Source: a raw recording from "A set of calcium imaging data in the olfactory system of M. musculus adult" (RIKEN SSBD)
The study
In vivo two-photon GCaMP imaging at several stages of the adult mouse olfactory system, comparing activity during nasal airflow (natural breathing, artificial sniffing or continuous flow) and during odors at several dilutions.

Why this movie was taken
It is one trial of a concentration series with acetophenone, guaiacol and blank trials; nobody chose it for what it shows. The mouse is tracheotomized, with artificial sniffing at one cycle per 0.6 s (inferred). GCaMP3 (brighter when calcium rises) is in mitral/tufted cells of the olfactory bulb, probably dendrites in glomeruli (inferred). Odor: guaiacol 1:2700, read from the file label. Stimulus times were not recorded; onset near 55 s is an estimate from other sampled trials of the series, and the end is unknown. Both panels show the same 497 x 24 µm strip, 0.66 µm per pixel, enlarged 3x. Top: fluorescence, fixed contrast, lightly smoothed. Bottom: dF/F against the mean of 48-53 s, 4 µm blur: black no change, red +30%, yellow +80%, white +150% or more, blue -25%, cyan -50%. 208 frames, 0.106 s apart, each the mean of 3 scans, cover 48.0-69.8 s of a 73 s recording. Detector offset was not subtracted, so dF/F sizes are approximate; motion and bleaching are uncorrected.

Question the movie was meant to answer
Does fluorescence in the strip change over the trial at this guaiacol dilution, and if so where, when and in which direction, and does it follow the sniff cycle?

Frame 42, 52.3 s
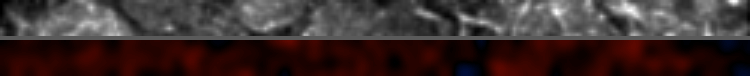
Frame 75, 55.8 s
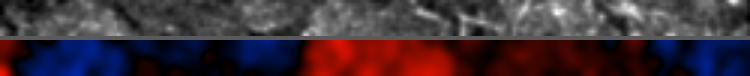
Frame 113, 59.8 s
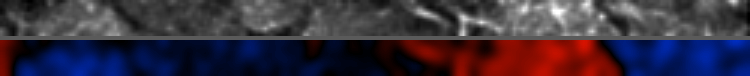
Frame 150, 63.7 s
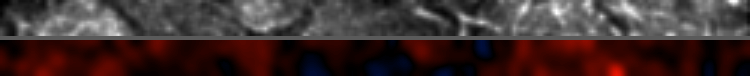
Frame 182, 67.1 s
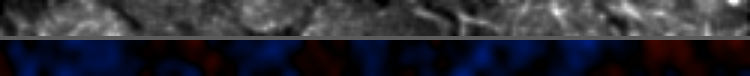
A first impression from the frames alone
Two neighbouring glomeruli answer one weak odor in sequence: one starts early and fades, the other builds over several sniffs. Seen: the first responder rises from about 55.1 s, is uniformly raised at 55.8 s (about +20%) and is near or slightly below baseline in the 58.5 and 59.2 s frames. The second responder shows eight enlarged sniff-paced peaks from about 57.0 to 61.2 s, growing to about 59.4 s. Notes: at guaiacol 1:100 the second responds within the first sniff, so the order depends on concentration. Inference: a sensitive, adapting or depressing input is followed by a weaker input that needs repeated inhalations. Alternatives are a slow rise of odor concentration in the nose, or excitation and disinhibition relayed from the first glomerulus.

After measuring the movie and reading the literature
Weak odor shifts activity between two neighbouring glomeruli
In the one weak guaiacol trial examined, one patch of the mouse olfactory bulb brightened from the first or second sniff and then faded by about half, while a neighbouring patch first dimmed and then brightened over about eight sniffs; the cause is untested.

What could not be tested comes first: there is one trial at this dilution, in one mouse, with no odor, valve or sensory-axon record. The cause and the repeatability of what follows are open.

Seen in 1 of 5 movies: in the glomerular layer during weak guaiacol (1:2700), one stretch of mitral/tufted neuropil (R1) rises at 55.27-55.37 s, is strongest on sniffs 2-3 and falls to about half (gray dF/F 0.30 to 0.13). Its neighbour (R2) dips on sniff 1, rises from 56.2-56.9 s and climbs from 0.05 to 0.46. The result holds in both halves of the rows, in 6 of 6 sub-bins of R1 and 7 of 7 of R2, and the contrast (0.58) far exceeds the blank (-0.04) and five pre-odor windows (at most 0.07). Averaging, display or motion are unlikely to produce opposite trends side by side.

The first description needs narrowing. R1 does not reach baseline; the frames cited are sniff troughs. Nor are only two glomeruli involved: three other regions ramp with R2 (r 0.93-0.98), while a fourth stays depressed and flat.

Order varies between trials. R1 leads in the 2 acetophenone trials, R2 leads in the 1 guaiacol 1:100 trial, and neither rises in the blank. R1 fades in none of the 3 other odor trials.

My best guess, about 40%, is that effective guaiacol drive builds over several sniffs and recruits the guaiacol-preferring regions together; the strip pattern moves from acetophenone-like (r=0.96, sniff 2) to guaiacol-1:100-like (r=0.93, sniff 10). This does not explain R1's fade. Restraint of R1 by its neighbours is possible, but at guaiacol 1:100 R1 rises while R2 peaks and does not increase as R2 declines. Adaptation of R1 is also doubtful, since the larger R1 response at 1:100 does not fade; the acetophenone trials help less, because the indicator may be near its ceiling there. Acetophenone left in the line would explain the fade; the blank and the late R1 response at 1:100 argue against it, if file numbers are trial order.

The nearest paper opened, PMC8059884, already reports facilitating and adapting responses that depend on glomerulus, odorant and concentration; PMC11908152 explains non-monotonic output by inhibition between glomeruli. What is left as new is the reversal of order between two dilutions, one trial each. The deciding test is shuffled repeats at 1:2700 without prior acetophenone, with a photoionization trace and axon calcium in the same glomeruli.

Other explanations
1. Facilitation of glutamate input or of the external-tufted-cell loop at constant odor level, about 20%. For: documented in mitral/tufted glomeruli (PMC8059884). Against: four regions ramp in step.
2. Acetophenone carry-over washing out over about 4 sniffs, on top of a slow guaiacol rise, about 20%. For: early pattern matches acetophenone (r=0.96); it would explain R1's fade, which my first choice does not; R1 is nearly equally driven at 1:900 and 1:2700 (0.95-1.02 and 0.91-0.97), so traces could matter. Against: blank (file 6) shows R1 down (-0.12 to -0.08), and guaiacol 1:100 (file 7) has R1 at only 0.03 on sniff 1, if file numbers are trial order (inferred).
3. First reader's adapting or depressing input to R1, about 10%. Against: at guaiacol 1:100 R1 is larger and does not fade while its sniff modulation is intact. The acetophenone trials are weaker evidence, because R1's sniff modulation shrinks from about 0.13 to 0.04, so GCaMP3 may be near its ceiling and could hide adaptation.
4. Relayed disinhibition only, about 7%. For: R2 dips on sniff 1 in both acetophenone trials. Against: R2 ends well above baseline, and under acetophenone it rises while R1 is maximal.
5. Motion, focus or display artefact, about 2%. Remaining probability: other causes.

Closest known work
Nearest opened: PMC8059884 (passages read). Mitral/tufted-dendrite glutamate and calcium show facilitating, adapting and suppressive responses over repeated inhalations, varying with glomerulus, odorant and concentration; higher concentration gives more adaptation in sensitive glomeruli and slowly increasing responses in weakly responsive ones. Same: adapting and building responses side by side in one field, changing with concentration. Differs: here fade and build occur at the weak dose, in one GCaMP3 trial. Left as new: only the reversal of order between two dilutions, one trial each.

PMC11908152 (passages read): non-monotonic mitral/tufted glomeruli from intra- and interglomerular inhibition. Differs: across concentrations, not across sniffs.

PMC6397951 (passages read): glomerulus-specific onset latencies within about 150 ms. Differs: delay here is 0.9 s or more.

PMC7335155 (passages read): antagonism in sensory neurons; background only.

PMC12236928 (abstract only) and PMC5684307 (abstract only): earliest responders represent odor identity across concentration. The reversal would be a possible exception, but between trials and over several sniffs.

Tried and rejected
Motion: no per-sniff shift in the main movie (a first script failed on a library argument). Duplication and saturation: negligible. Choice of rows, sub-bins, baseline, sniff phase and threshold: result unchanged. R1's return to baseline: rejected, frames were sniff troughs. Simple restraint of R1 by R2: weakened by guaiacol 1:100, where R1 neither stays low when R2 peaks nor rises as R2 declines. Template fit per sniff: acetophenone weight 0.35 to 0.11, guaiacol -0.17 to about 0.3, 68-93% explained; descriptive, cannot separate carry-over from cross-tuning. Odor-delivery search: nothing specific to guaiacol.

